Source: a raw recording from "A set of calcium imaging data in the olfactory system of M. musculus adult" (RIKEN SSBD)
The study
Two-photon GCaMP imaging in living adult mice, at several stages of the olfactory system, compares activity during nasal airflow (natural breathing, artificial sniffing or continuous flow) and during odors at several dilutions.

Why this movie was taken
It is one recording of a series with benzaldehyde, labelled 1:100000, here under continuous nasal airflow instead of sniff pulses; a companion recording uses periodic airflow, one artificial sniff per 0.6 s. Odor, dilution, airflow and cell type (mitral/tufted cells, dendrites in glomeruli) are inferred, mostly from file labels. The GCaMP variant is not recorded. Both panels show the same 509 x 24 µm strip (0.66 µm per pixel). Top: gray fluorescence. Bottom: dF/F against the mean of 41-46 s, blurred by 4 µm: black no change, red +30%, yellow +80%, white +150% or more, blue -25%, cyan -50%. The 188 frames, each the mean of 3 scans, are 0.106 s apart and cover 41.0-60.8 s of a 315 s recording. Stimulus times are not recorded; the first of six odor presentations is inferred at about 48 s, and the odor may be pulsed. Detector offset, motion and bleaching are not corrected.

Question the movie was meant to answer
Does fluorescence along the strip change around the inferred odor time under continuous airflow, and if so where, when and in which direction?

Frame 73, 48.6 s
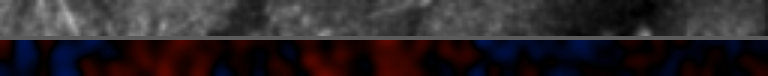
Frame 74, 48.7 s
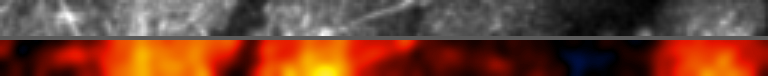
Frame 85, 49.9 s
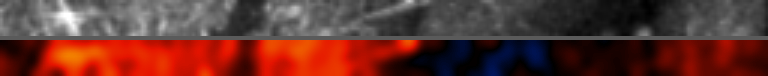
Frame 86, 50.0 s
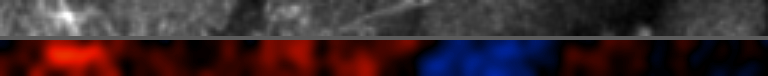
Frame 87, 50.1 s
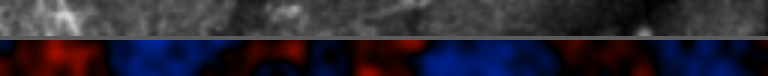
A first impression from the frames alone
Paired glomerular bursts under airflow labelled continuous, with no third burst. Seen: the excited patches peak at about 49.0 s, drop to about +35-40%, peak again lower at about 49.6 s (0.64 s apart), then fall below baseline when a third beat would be due. No patch shows this rhythm before or after. Inference: if airflow is really continuous, the pacing comes from pulsed odor delivery, the animal's breathing, or an intrinsic burst-and-inhibition cycle of the glomerular network. The nearly equal interval in the sniff-pulse companion favors delivery. The smaller second burst is a paired-pulse-like depression that could be presynaptic (GABA-B) or receptor adaptation. An intrinsic rebound cycle, although less likely, would be the novel outcome.

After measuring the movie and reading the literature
Two odor-time bursts, probably two odor pulses
In one recording, patches of a mouse's olfactory bulb light up twice about 0.64 s apart when odor is inferred to arrive under steady airflow; a companion recording with sniff-like airflow shows a very similar pair, so two odor pulses are the likeliest, though untested, cause.

What would decide the cause is missing: there is no valve or breathing log, no unpulsed odor step, and only one of six presentations. What is seen is one pair of bursts in one recording under steady airflow. The pair fills 41 of 43 responding blocks along the strip. Strong patches peak at about 48.9 s, fall, and peak again at about 49.6 s, 0.638 s apart. The second peak is smaller in 41 of 41 blocks, and none has a third. Left, middle and far-right patches then dip below baseline; the weak neighbor does not.

The raw data, not the display, carry this. There was no movement or frame repetition during the bursts, and the dark region does not follow them. Averaging three scans did not make two peaks out of one simulated odor step. Color saturation affects the strongest patches, but unclipped ones show the same pair.

What sets the pace is inference. The sniff-pulse rhythm is 5 to 24 times weaker here than in the companion, so the patches were not visibly paced by airflow before odor. Yet the companion gives a similar pair: 0.610 s apart, the same ratio of 0.82, and an airflow period of 0.593-0.597 s. A shared external schedule, two odor pulses in a steady carrier stream, is simplest, and the record warns that odor may be pulsed. I put it at about 85%.

Some measurements pull the other way. The spacing is usually 6 frames here but 5 in the companion. Bursts start about 0.27 s earlier here. In the companion, the missing third burst cannot be credited to odor offset alone: left and middle patches are suppressed after odor, and the far-left edge keeps a small third bump. Weak airflow-band power remains in the middle patch, so residual breathing is not excluded. An intrinsic rebound is about 4%.

The smaller second burst does not identify a mechanism. Removing an approximate tail brings the ratio to 0.86-1.02; GABA-B inhibition, receptor adaptation and a weaker second pulse are untested.

The probable source, Iwata and colleagues 2017, could not be read. The nearest paper opened, PMC9145232, already shows mitral/tufted cells following odor pulses with external airflow held constant; rats show no slow bulbar rhythm under continuous airflow (PMC3027679). Nothing here is established as new. The other presentations or a valve log would settle it.

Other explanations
1. Intrinsic glomerular burst, inhibition and rebound during one odor step (about 4%). For: airflow otherwise unmodulated; undershoot in 3 strong patches; the interval is slightly longer than the airflow period. Against: close match to the companion's interval and ratio, and zero-lag synchrony of separate patches. Not excluded without a valve log.
2. Residual breathing or flow disturbance during odor only (about 8%). For: a plausible breathing interval (general knowledge), and valve switching can disturb flow. Against: no such rhythm before or after. Weak airflow-band power remains in middle and process (0.014-0.016), so weak breathing-linked flow is not excluded.
3. Imaging artefact (about 1%). Against: no shift, no repeated frames, quiet dark region. In a simulation, 3-scan averaging and sampling turned a single odor step with GCaMP-like decay into 1 peak and two pulses into 2. That test assumes one simple kernel without adaptation.
4. Cause of the smaller second burst: cannot tell. After subtracting an approximate tail, second/first is 0.86-1.02, so real depression is small or absent in some patches. Presynaptic GABA-B, receptor adaptation and a weaker second pulse are all untested.

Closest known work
Nearest opened: PMC9145232 (passages read). Mouse mitral/tufted cells couple to odor pulsed at 2 and 20 Hz while blank valves hold airflow constant, and couple less to continuous odor. Same: bulb output follows odor pulses under constant external flow. Differs: electrophysiology, freely breathing mice, pulse trains. Left as new: nothing established; only that one two-burst glomerular event resembles it.
PMC3027679 (passages read): continuous deodorized nasal airflow never induced a slow rhythm in rat bulb LFP. Agrees with the flat baseline here; no odor in that test.
PMC7378796 (passages read): sniff-locked GCaMP signals; respiration, not odor pulses.
PMC12506969 (read in part): second-hand summary of Iwata 2017.
PMC6597857 (one passage): artificial inhalation imaging; not the same test.
PMC8127944 (abstract opening only): plume responses; not opened.
PMC7406285: tried, not in the open collection.

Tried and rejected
Residual airflow rhythm as pacemaker: its component is roughly 5-24 times weaker than in the companion, where the same fit finds it. Other pairs by matched filter: none. Saturation as cause of the smaller second burst: it persists in unclipped patches. Motion and repeated frames: none found, with a positive control. Averaging and sampling as cause of two peaks: not in the simulated case. The third-burst count is insensitive in the companion, because its airflow rhythm inflates the noise threshold. Literature searches found neither the source paper nor a direct test of second-sniff GABA-B depression. Not possible: valve log, later presentations, absolute dF/F (offset unknown).

